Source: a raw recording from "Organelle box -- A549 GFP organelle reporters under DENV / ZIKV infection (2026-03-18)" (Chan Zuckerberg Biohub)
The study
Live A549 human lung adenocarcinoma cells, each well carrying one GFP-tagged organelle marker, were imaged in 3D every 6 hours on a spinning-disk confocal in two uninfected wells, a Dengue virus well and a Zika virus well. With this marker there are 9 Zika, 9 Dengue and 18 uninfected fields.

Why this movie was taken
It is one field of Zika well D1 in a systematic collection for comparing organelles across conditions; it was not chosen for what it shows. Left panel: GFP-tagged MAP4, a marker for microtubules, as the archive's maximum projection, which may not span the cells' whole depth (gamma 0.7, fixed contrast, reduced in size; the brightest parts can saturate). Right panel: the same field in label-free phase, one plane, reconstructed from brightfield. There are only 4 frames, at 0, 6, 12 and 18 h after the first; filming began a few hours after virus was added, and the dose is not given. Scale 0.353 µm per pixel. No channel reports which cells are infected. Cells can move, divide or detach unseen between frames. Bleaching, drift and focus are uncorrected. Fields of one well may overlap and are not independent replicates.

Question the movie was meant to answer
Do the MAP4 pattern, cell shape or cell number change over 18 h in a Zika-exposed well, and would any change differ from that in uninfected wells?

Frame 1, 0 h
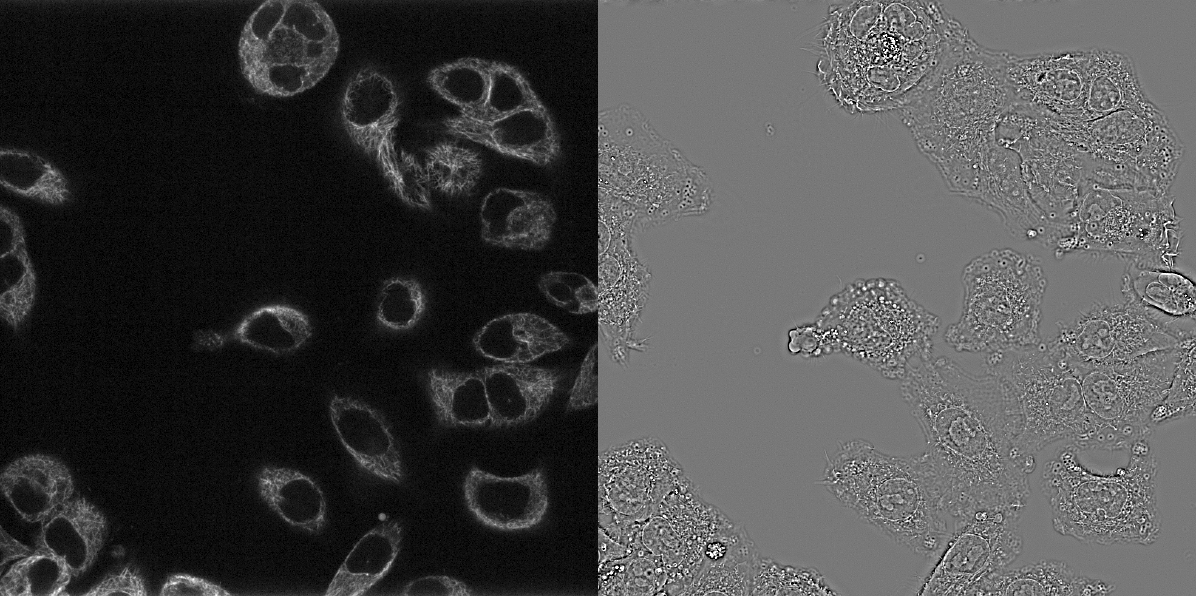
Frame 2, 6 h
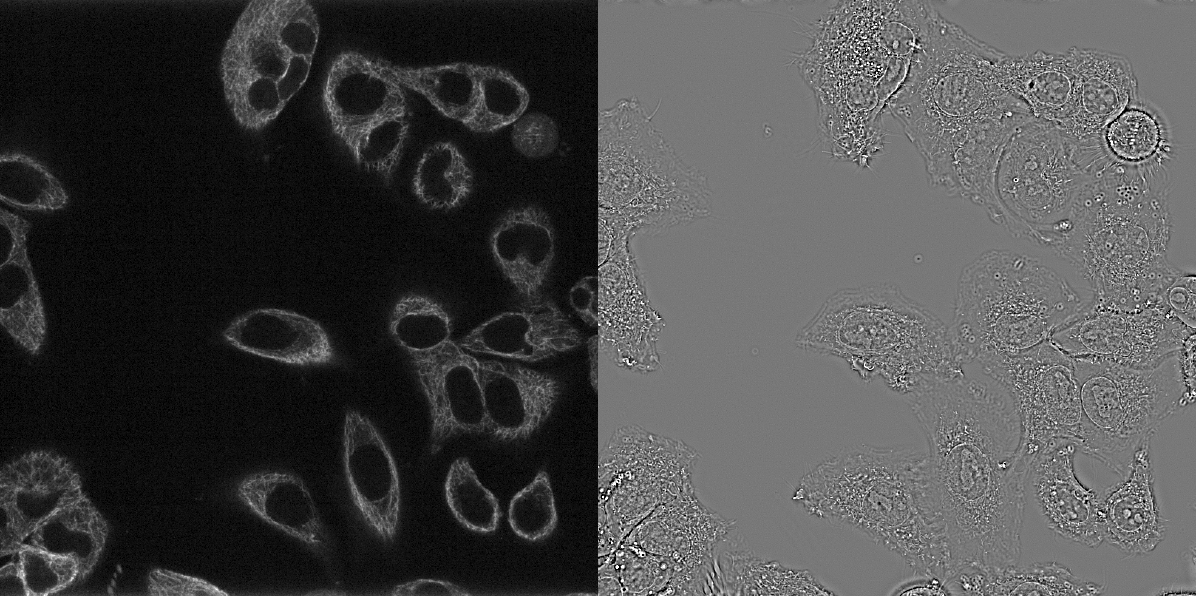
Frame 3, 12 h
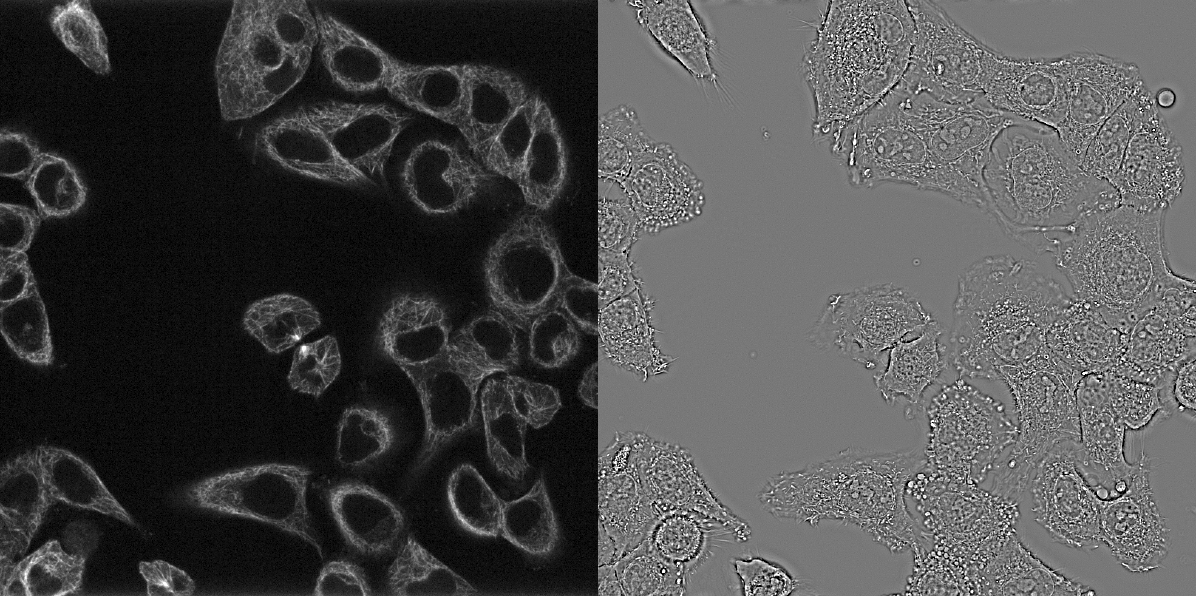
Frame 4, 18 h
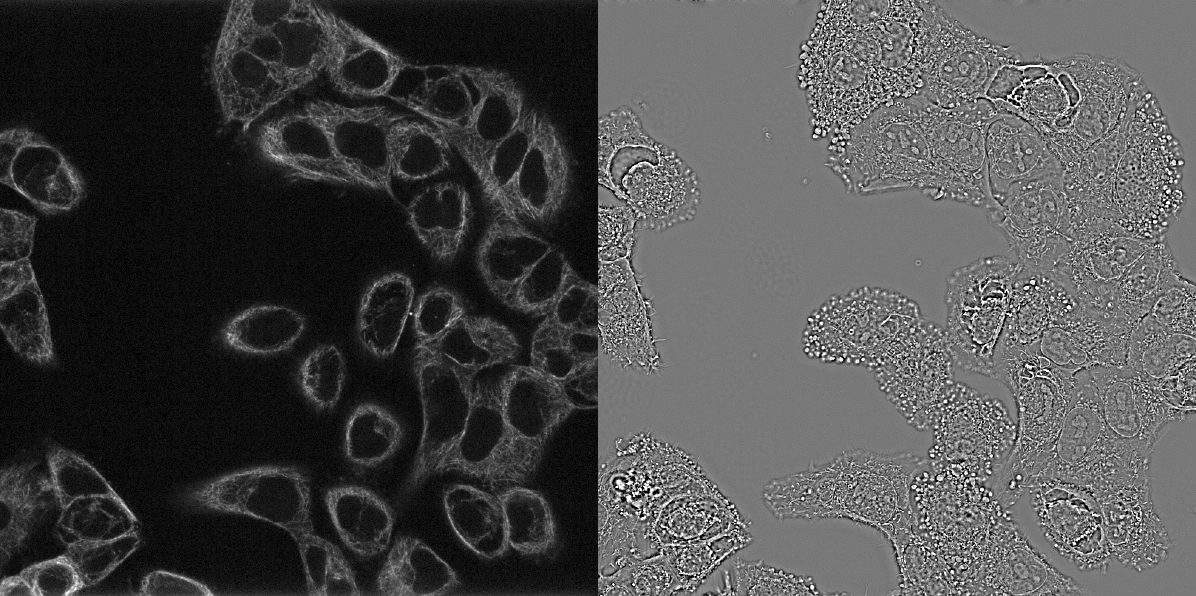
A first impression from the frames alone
Vacuoles swell outside a retained perinuclear MAP4 cage within one 6 h interval. At 12 h this cell has a round nucleus and an ordinary cage. At 18 h large MAP4-free voids flank the nucleus, yet a filament-bearing layer still lies between the nucleus and the voids, and thin filament septa separate compartments. The nucleus stays rounded. Thus swelling was fast and the microtubules were rearranged rather than lost. Zika-induced ER vacuolation is known from other work (PMC6971992). The retained inner layer suggests, as inference, that the swollen compartment was not simply the nuclear envelope ballooning outward; peripheral ER, late endosomes or macropinosomes remain possible. The left-edge cell, with one large crescent-shaped compartment, may be a different geometry of the same process.

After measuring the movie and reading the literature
Zika-well vacuoles leave microtubules around some nuclei
Between 12 and 18 hours a cell in the Zika-treated well filled with large clear vacuoles while a thin layer of microtubule marker stayed around its nucleus, but the layer was complete in only 3 of 6 vacuolated cells measured, so it does not show where the vacuoles come from.

What cannot be tested comes first: nothing here marks infection, ER, endosomes or the nuclear envelope, the GFP is a projection, and all Zika fields share one well. Cause and vacuole origin are therefore inference.

The observation stands. At 12 h the target cell has a round nucleus and an ordinary MAP4 cage. At 18 h three voids of about 85, 23 and 20-25 µm² flank the nucleus. The two measured against background are at or near it where MAP4 stood six hours earlier, and phase shows rimmed lumens. A MAP4 layer separates nucleus and voids at 45 of 45 void-facing positions along the edge traced. 'Fast' means only within 6 h. MAP4 inside the approximate outline fell by 27% and the layer dimmed, so 'rearranged rather than lost' is not shown.

The vacuolation repeats in 2 of 2 other Zika fields and in none of two uninfected and one Dengue field. An automatic count of rimmed MAP4-dark regions at 18 h gave 10, 16 and 8 in Zika fields against 1, 1 and 0, and zero in every Zika field at 0 and 6 h. A dark-edge index rose 2.5-2.9-fold in all three Zika fields and fell in the others, at three thresholds.

The interpretation is narrower. The inner layer argues against nuclear-envelope ballooning in the target, but it was complete in only 3 of 6 cells. In the other three, one void-facing stretch passes the threshold at 20-42% of positions. This depends on threshold: at a laxer one it is 33-86%, so a faint layer may remain in some. In two ZIKV_7 cells another face has a clear layer (90-100%). In several cells the brighter contour lies outside the vacuole. 'Outside a retained cage' is therefore not general; a cage split into inner and outer parts fits some cells. Projection could stack layers from different heights, but it cannot create the empty voids within the imaged slices.

Both ingredients are known: ER-derived Zika vacuolation, and a microtubule cage around replication vesicles and nucleus in Zika-infected A549 cells, in PMC13288479, the nearest paper opened. What may be new is only seeing, at 6 h intervals in live cells, how vacuoles and cage lie relative to each other. The main vacuolation paper could not be opened, so even that is uncertain. Ordinary cytopathic effect with an informative marker is the fair summary. Single z-planes with ER-lumen, lamin, fluid-phase and viral markers would decide.

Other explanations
1. Nuclear-envelope (perinuclear space) ballooning. Against in the target: continuous MAP4 layer, 45/45 positions above 40. For elsewhere: three cells have void-facing stretches with weak MAP4. Fraction above 34 is 0.42 (left crescent), 0.29 (ZIKV_7 200,307) and 0.20 (ZIKV_7 446,241). At a laxer 28 these become 0.86, 0.62 and 0.33, so the first two may have a faint layer. Cytoplasm without microtubules is invisible here. About 20% as a contributor in the well, 8% in the target.
2. Macropinosomes or endolysosomes. A549 can undergo drug-induced methuosis (PMC9267113, abstract only). Not tested; about 22%.
3. Projection effect. The voids are at background in a maximum projection, so no imaged filaments overlie them. But a projection can stack layers from different heights into one apparent inner line, and unseen slices may hold filaments. About 10% for the inner layer.
4. Intercellular gap or cell-in-cell. Against: one ordinary cell at 12 h, one nucleus, outer MAP4 rim. About 4%.
5. Well, light or focus effect. The other three wells lack it, but one well per virus. About 8%.

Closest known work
NEAREST OPENED: PMC13288479 (keyword passages): Zika/West Nile in A549; a microtubule cage surrounds replication vesicles and the nucleus. Same cells and cage; giant vacuoles not in the passages read.
PMC6971992 (keyword passages): review of ER-derived Zika vacuolation and paraptosis-like death, citing Monel 2017. Same vacuolation; no microtubule layer in passages read.
PMC8699624 (keyword passages): SNB19 cells; microtubule cage round the Zika viroplasm and a microtubule cluster at its core. Same cage, different cells; no vacuoles in passages read.
PMC9555206, PMC7508361 (keyword passages): Zika vacuoles in neural progenitors and myoblasts; no vacuole-microtubule arrangement in passages read.
PMC7381349 (one passage): cites microtubules around replication factories.
PMC5470047 (Monel 2017): tried, not available, so its figures are unchecked.
PMC9267113: not opened, abstract in a check.

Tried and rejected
Long-bright-ridge length in phase was uninformative: near zero, and highest in Dengue at 18 h (63 against 47, 40 and 0 in Zika). Left-void segmentation at threshold 36 leaked into background; 30 was used. Two arcs were dropped for too few void-facing positions: main lower-right (0.33; its layer fraction 0.70) and ZIKV_3 right (0.05). The automatic lumen count was not checked region by region, may include nuclei, and has false positives (0-1 per frame) in controls; it does recover all three target voids. Uninfected_2 cell near (499,192) looks compartmented but lacks a large smooth rimmed lumen. Vacuolated cells were not counted; arcs were hand-drawn and cells hand-picked. The noise null fails in one place: the ZIKV_7 'nucleus' box exceeds 34 in 13% of samples because it catches nearby filaments, so the 0.29 for that face may be overstated.

